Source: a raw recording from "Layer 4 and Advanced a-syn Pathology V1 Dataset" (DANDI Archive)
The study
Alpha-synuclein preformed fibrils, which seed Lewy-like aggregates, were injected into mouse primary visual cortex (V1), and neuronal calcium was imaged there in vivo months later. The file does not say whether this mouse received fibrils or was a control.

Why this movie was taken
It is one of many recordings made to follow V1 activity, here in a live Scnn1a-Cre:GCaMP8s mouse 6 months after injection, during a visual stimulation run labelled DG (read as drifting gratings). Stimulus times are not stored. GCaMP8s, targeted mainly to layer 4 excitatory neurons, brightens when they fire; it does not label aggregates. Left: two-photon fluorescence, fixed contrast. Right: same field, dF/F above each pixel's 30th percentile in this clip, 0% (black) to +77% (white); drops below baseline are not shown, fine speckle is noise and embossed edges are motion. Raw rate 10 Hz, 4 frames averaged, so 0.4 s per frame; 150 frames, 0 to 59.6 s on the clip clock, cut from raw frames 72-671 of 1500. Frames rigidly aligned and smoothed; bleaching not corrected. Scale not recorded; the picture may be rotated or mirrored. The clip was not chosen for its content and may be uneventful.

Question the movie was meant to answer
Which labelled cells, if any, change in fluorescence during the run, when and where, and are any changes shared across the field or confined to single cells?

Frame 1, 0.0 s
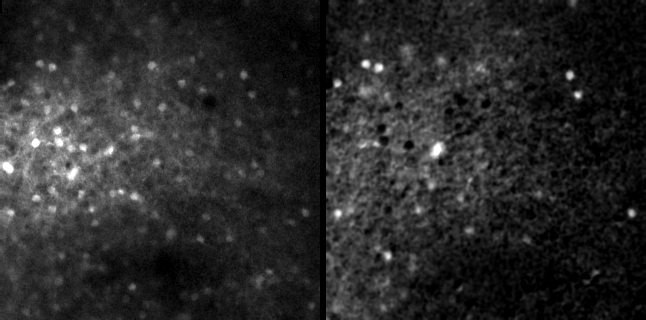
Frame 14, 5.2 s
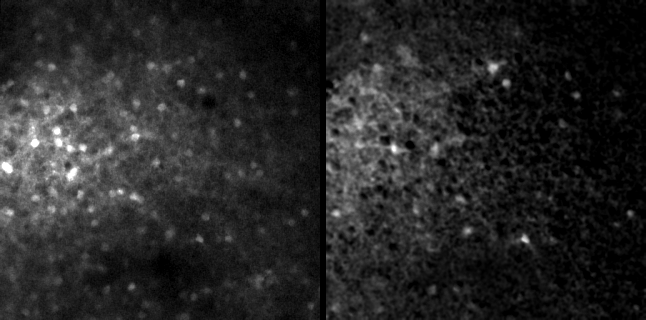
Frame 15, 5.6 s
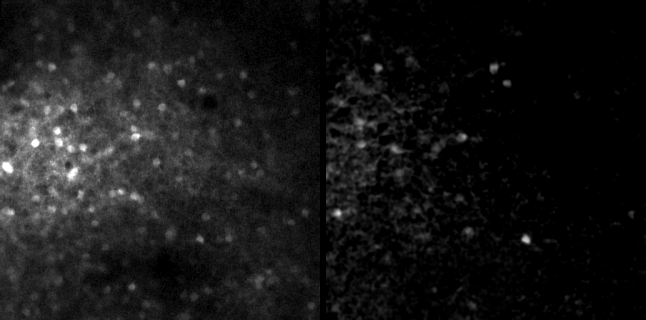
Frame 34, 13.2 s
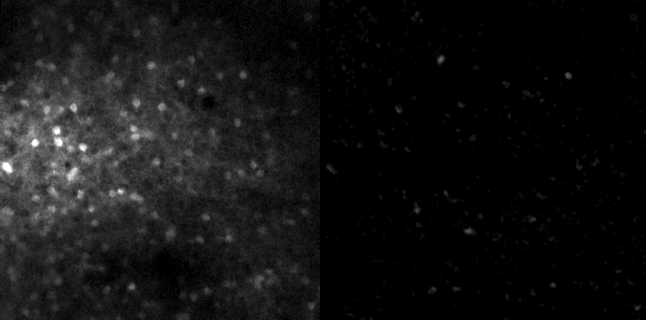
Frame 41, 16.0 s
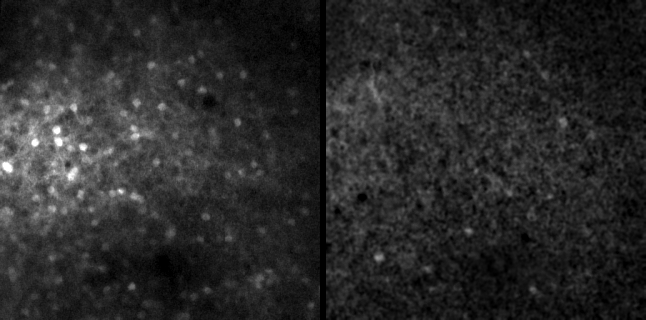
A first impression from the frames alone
The opening set of active cells largely reappears about 55 s later. Seen: the scattered somata elevated at 0.0-3.2 s include both upper-margin neighbours, both upper sparse-side neighbours, a dense-side edge soma and the distant sparse-edge soma. Somata at matching positions are elevated together again at about 54.4-56.8 s, most clearly at 56.0 s. In between, these cells mostly appear singly or in partial sets. The strongest opening cell does not return, so the match is partial. Inference: a widely spaced multi-neuron pattern is reused, perhaps because the same grating recurred or a similar arousal state returned. The notes describe these as separate events. Caution: both windows are generally active, so frequently active cells could coincide by chance.

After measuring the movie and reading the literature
Opening active cells do not return as group
Six named neurons in mouse visual cortex that were bright at the start of the clip brighten again about 55 seconds later, but only 8 of the 25 opening cells come back, about the number expected by chance when many cells are active in both periods.

The tests that would settle this cannot be run: there is no grating log, running or pupil record, and only 600 of 1500 raw frames are here. What can be tested is whether the opening set returns more than chance predicts.

The reader's claim was that the neurons active at the start largely come back about 55 s later. They do not: 8 of 25 opening cells return, with 8.3 expected among 75 active ROIs. The other 17, including some of the strongest, stay quiet, and 17 of the 25 late cells are newcomers. Response strengths in the two windows are unrelated (rho 0.01), and a shuffle preserving each cell's and each window's activity gives 9.3±2.0 shared cells. Planting a repeat of 60 or 80% of the opening cells gives z 3.0 and 4.3, but 40% only 1.8. A large return is excluded; a small reused core is not.

The cells picked out are real. All six named somata rise by 42-72% dF/F in both windows, and no more than two are on together in frames 11-136. Sub-pixel registration and neuropil subtraction rule out movement and haze as the main cause.

Some results favour the reader. Up to 7 opening cells are on in one late frame, more than independently shifted traces give (4.6, p 0.015); the window version gives p 0.04-0.14. The eight shared cells are all on in one late frame and at most three elsewhere. But 19 of 75 cells are on in that frame, and random sets of 25 reach 7.6. Applying the same recipe to the opening and about 17-20 s yields 7 cells, equally isolated. The neat match is thus what choosing cells on in both of two busy periods produces. It shows shared timing, not shared identity.

The excerpt matters: it starts with activity already under way, so the opening set partly holds decaying signals. Four-frame averaging and the 30th-percentile display did not create the six events, which persist in recomputed traces; the display may aid selective noticing by showing only rises.

Cause is untested. All five grating movies show a 4.0 s period that the one spontaneous run lacks, but phases and finer scans disagree, and similarity falls at 12-14 trial lags. None of five other movies shows the return at the same window; two reach uncorrected p<0.05 elsewhere.

The record has no such analysis. The nearest paper opened, PMC8376248, already shows recurring V1 ensembles in layer 2/3. Nothing new is established here, and with injection status unknown nothing bears on alpha-synuclein.

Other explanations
1) A small true group of up to 8 cells is reused. For: clear amplitudes, tight isolation, circular-shift p 0.015. Against: no excess over activity-matched expectation, and an equally isolated 7-cell match in mid-clip. Not excluded, since a 40% planted repeat gave only z 1.8. About 8%.
2) The same grating recurred. For: 4.0 s is among the four strongest periods in all 5 grating movies and not in the 1 spontaneous run. Against: a finer scan peaks at 39.25 raw frames here but 52.5 in rec_16238963, calcium phase differs between movies, and population similarity at trial lags 12-14 is below the shifted null (z -1.1 to -3.2), though that null ignores slow drift. The deciding test, alignment to the grating log, cannot be run. About 5%.
3) Shared arousal or field-wide drive. Compatible with the best explanation; would explain both busy periods but not a specific set. Untested, no running or pupil data.
4) Motion, focus or neuropil artefact. Against: sub-pixel shifts and soma peaks well above noise after neuropil subtraction. About 2%.
5) The opening set is partly the decaying tail of earlier activity: several cells decline from frame 1. True for some cells; makes the set's edge arbitrary.

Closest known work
Nearest, PMC8376248 (opened, passages): 'Long-term stability of cortical ensembles', mouse visual cortex layer 2/3, spontaneous and evoked; co-active groups recur within and across sessions, tested against circularly shifted surrogates. Same: recurring multi-neuron co-activity in V1 calcium imaging. Differs: layer 2/3, many repeats, above shuffles; here one pair of windows in layer-4-targeted cells, not above activity-matched chance. Left as new: nothing established.
PMC8643497 (opened, passages): striatal fibrils, somatosensory layer 2/3, 9 months; raised activity and whisking-related pairwise correlations. Differs in area, layer and question.
PMC3689151 (abstract only): repeating multineuron spike sequences ex vivo in CA3.
PMC5030095 and PMC9481246 (abstracts only): behavioural state modulates V1; a possible source of shared rises, not tested here.
PMC11015011 (abstract only): stimulus-related V1 ensembles.

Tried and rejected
Circular shifts as the deciding null: rejected because they destroy field-wide rises, though they favour the reader and are reported. Following cells into the 3-month movie: 23 of 53 overlapping ROIs matched, only 3 of the 8 shared, so uninformative. Recovering the grating schedule from field brightness: 4.0 s peak but inconsistent phase and finer scan, so no stimulus claim. Trial-lag similarity: dominated by short-lag persistence and unstable in some movies. First registration call failed on a library argument, rerun in a check. Not runnable: the remaining 900 of 1500 raw frames, grating log, running and pupil.

